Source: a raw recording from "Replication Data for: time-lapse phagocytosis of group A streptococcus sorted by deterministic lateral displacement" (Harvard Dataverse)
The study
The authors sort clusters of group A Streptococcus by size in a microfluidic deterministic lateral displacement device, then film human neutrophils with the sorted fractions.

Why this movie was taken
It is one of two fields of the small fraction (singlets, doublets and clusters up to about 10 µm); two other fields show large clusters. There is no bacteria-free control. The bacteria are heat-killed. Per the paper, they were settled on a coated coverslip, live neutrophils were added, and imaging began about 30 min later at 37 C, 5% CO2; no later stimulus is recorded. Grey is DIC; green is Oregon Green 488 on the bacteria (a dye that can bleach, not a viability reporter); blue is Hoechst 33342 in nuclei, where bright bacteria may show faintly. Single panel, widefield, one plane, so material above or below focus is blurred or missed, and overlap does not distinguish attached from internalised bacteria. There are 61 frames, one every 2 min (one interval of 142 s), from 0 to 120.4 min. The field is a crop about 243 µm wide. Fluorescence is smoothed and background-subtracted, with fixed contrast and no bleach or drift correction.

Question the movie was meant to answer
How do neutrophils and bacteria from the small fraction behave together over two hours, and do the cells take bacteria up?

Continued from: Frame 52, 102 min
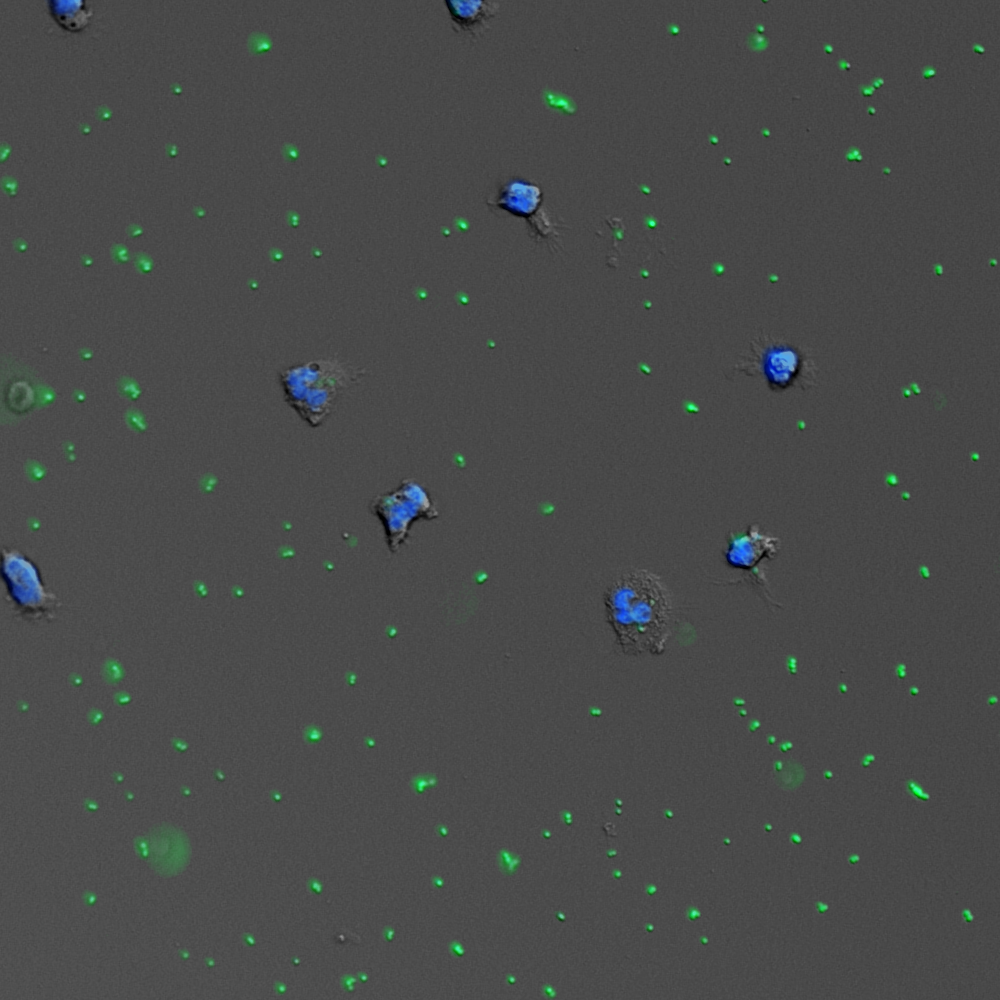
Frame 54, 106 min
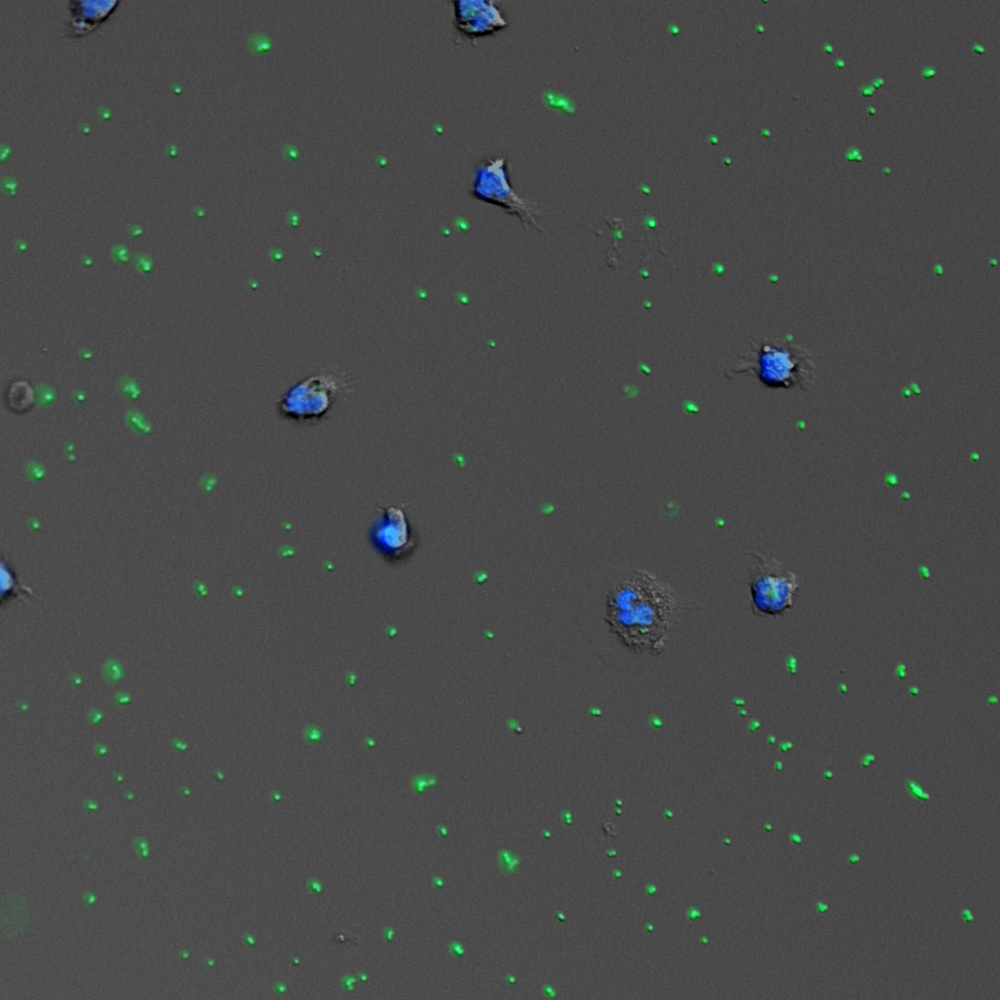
The late-activated neutrophil now holds its latest catch firmly. It rounds by 104 min, pulling in its rear fibres, then moves about 10 µm toward the large cell's flank by 106 min. Bright bacterial signal travels with it and ends up over the nucleus, while the glass where it contacted the chain is bare. This makes capture of the chain likely and phagocytosis probable, although surface attachment remains possible. A single bacterium just behind it from 104 min may have newly landed or been left behind.

The cargo-bearing central cell draws in its protrusions and rounds. Its nucleus blurs as it apparently rises out of focus, so the loss of visible cargo is not evidence of release or digestion. The cluster-bearing cell rounds and re-elongates within 4 min, keeping its signal.

The central cell's former partner crawls another 7-8 µm without a capture, and the left-edge cell moves partly out of view. The right cell stays rounded, and a bacterium that lands beside its fibres by 104 min remains there, so proximity alone is not enough. Other bacteria keep settling.

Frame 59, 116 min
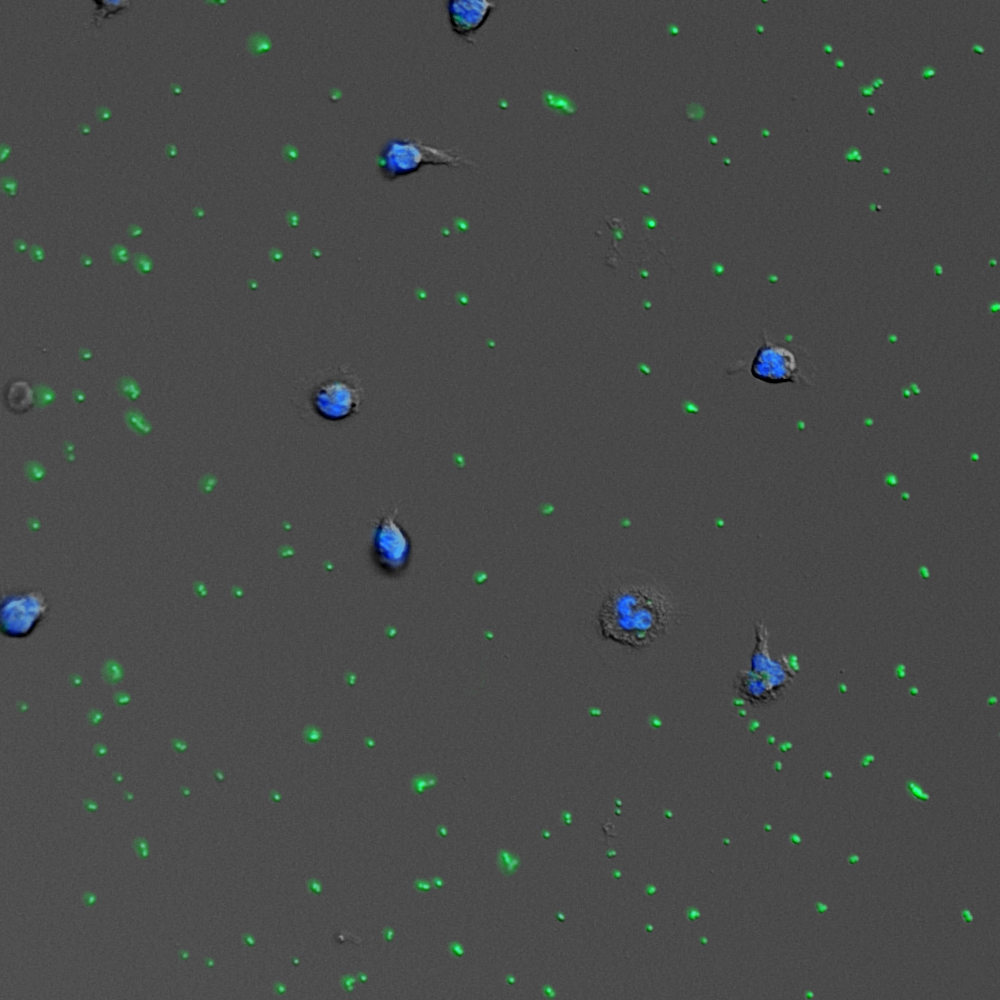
The late-activated neutrophil heads into a row of settled bacteria but has not yet visibly harvested it. After a near brush with the large cell at 108 min, it turns away, then crawls about 15 µm between 110 and 116 min, a broad ruffle in front and a tail behind. Its cargo stays around the nucleus. By 116 min its flank touches a cluster and its front reaches the row, but these targets remain in place.

The central cell's former partner advances about 23 µm, dragging a narrowing tail. A bacterium that had lain settled since 106 min disappears at its side between 114 and 116 min. Because settled bacteria here do not leave the glass on their own, capture is probable, although I see no clear new cargo. Its front now meets another bacterium, too recently to judge.

The cargo-bearing central cell comes back into focus by 110 min with faint signal over its nucleus, supporting retention, before alternately stretching and contracting. The cluster-bearing cell rounds, keeping a dim spot beside its nucleus. The right cell still ignores its neighbouring bacterium. Newly settled bacteria keep supply ahead of capture.

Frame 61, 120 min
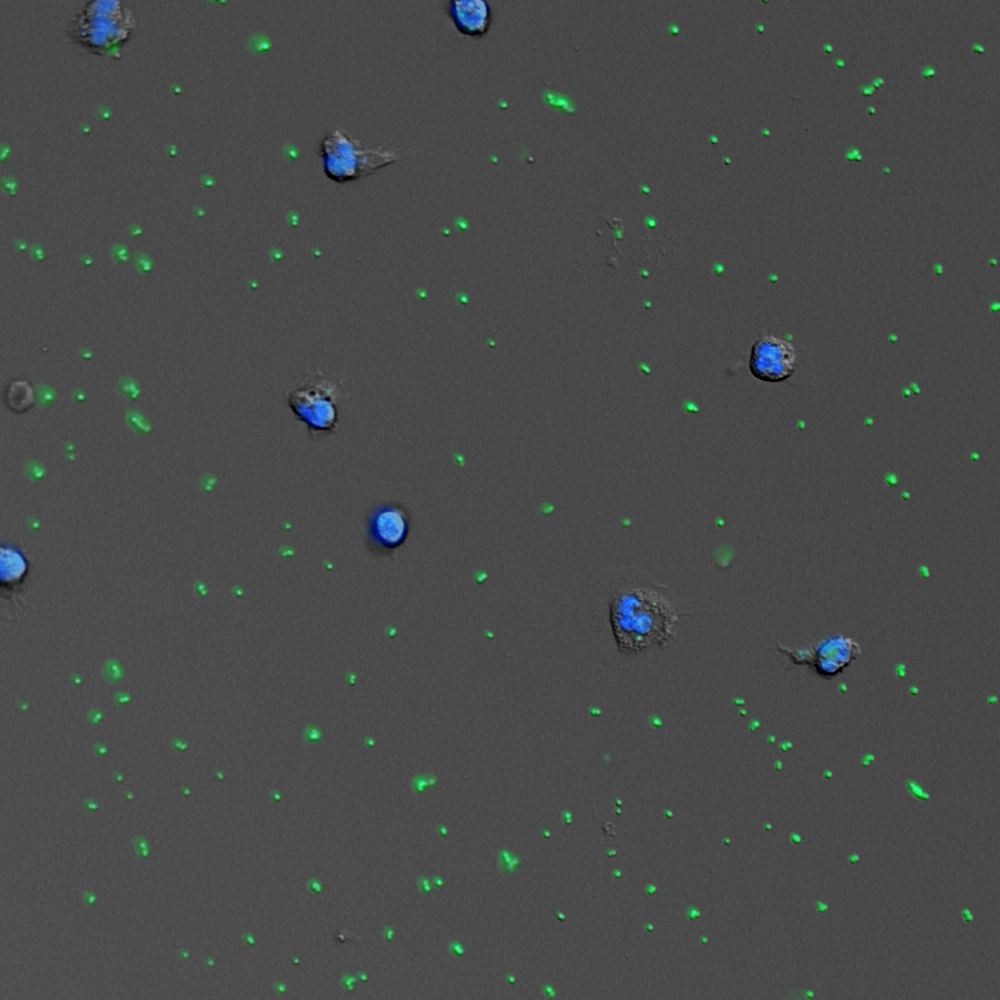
The late-activated neutrophil abandons the row it had touched and instead probably captures the cluster at its flank. By 118 min it has turned sharply and moved about 12 µm over the cluster. By 120 min it is another 7 µm on, with bright bacterial signal over its nucleus and fainter signal in the tail. The cluster's spot holds no comparably bright signal, while the row is intact, so front contact alone does not ensure uptake. Rac activity probably shifted to the flank, but spontaneous turning is possible.

The central cell's former partner crawls about 15 µm over the bacterium at its front, which disappears without clear new cargo, so capture is uncertain. The cluster-bearing cell respreads around dark vacuoles with only faint signal. A spread cell entering at the upper left carries signal at its margin.

Over two hours, motile neutrophils repeatedly collected and carried these small targets, making phagocytosis likely though not proven. Many bacteria remain uncaptured.

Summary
Neutrophils forage by crawling: actin pushes a ruffled front, myosin contracts the rear, and contact with a target can trigger engulfment. Here most cells began round and weakly spread; three had polarised by 6 min, and the lower cell followed at 38-40 min. The heat-killed bacteria kept settling throughout, so prey increased from a handful in focus to well over a hundred.

Motile cells moved over bacteria, which then left the glass and often travelled visibly with them. Settled bacteria did not leave the glass unless a cell reached them, so these removals are probably the cells' work. Probable captures came at 8-18 min, 26-28 min, 34-42 min (four by the former right-edge cell), 46 min, 58-72 min, 74-86 min, 100-106 min and 114-120 min. Between captures the cells repeatedly rounded, respread and reversed, so rounding was not death. Cargo often stayed near the nucleus, but it sometimes trailed in the tail, on retraction fibres or at the rear margin. Harvest was uneven: the late-activated cell was among the most productive, while the right cell took one bacterium at 26 min but lost its signal by 30 min. Contact did not ensure capture: the late-activated cell touched a row at 116 min, left it, and took the cluster at its flank. Supply outpaced removal, leaving most bacteria untouched at 120 min.

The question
Partly. The movie clearly shows motile neutrophils meeting, collecting and carrying small-fraction bacteria. The best evidence is 34-40 min (four bacteria vanish as signal accumulates in one cell), 66-68 min, 78-86 min and 100-106 min (a chain leaves the glass and its signal moves with the cell). Phagocytosis is likely but unproven: this is one focal plane, without an inside/outside stain, and some cargo was evidently accessible from outside, at 70-72 min when one cell took it from another's margin and at 94-98 min when signal trailed outside the cell body. Directed chemotaxis is not shown; approaches could be chance. Without a bacteria-free control, activation cannot be separated from the coated glass. This one small-fraction field cannot show whether cluster size matters.

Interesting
1. Bacteria passed from one neutrophil to another. The large cell moved bright cargo to its trailing margin at 46-50 min; at 70-72 min the late-activated cell pressed against it and left with about two thirds of that cluster's signal. The transfer is well supported, but whether the cargo had been expelled, or never engulfed, is unknown. Test with an inside/outside stain and a membrane label, to see if membrane is transferred too.

2. The right cell repeatedly formed dark vacuoles without bacterial signal (58-72, 92-96 min), after losing the signal it took at 26 min. It may favour macropinocytosis over phagocytosis; I am moderately unsure, since vacuolation could signal stress. Test with fluorescent dextran, a viability dye and a macropinocytosis inhibitor.

3. Cargo signal dims while free bacteria lose only about a tenth of their displayed brightness over two hours: abruptly in the central cell (20-22 min), and by about 92 min in the cluster-bearing cell, which then keeps a dim spot. Oxidant bleaching, acid or digestion could contribute, but confidence is low: so sudden a loss also fits a change of focus, cell shape or release. Test with z-stacks, a ratiometric pH label beside a stable dye, and NADPH oxidase inhibition.

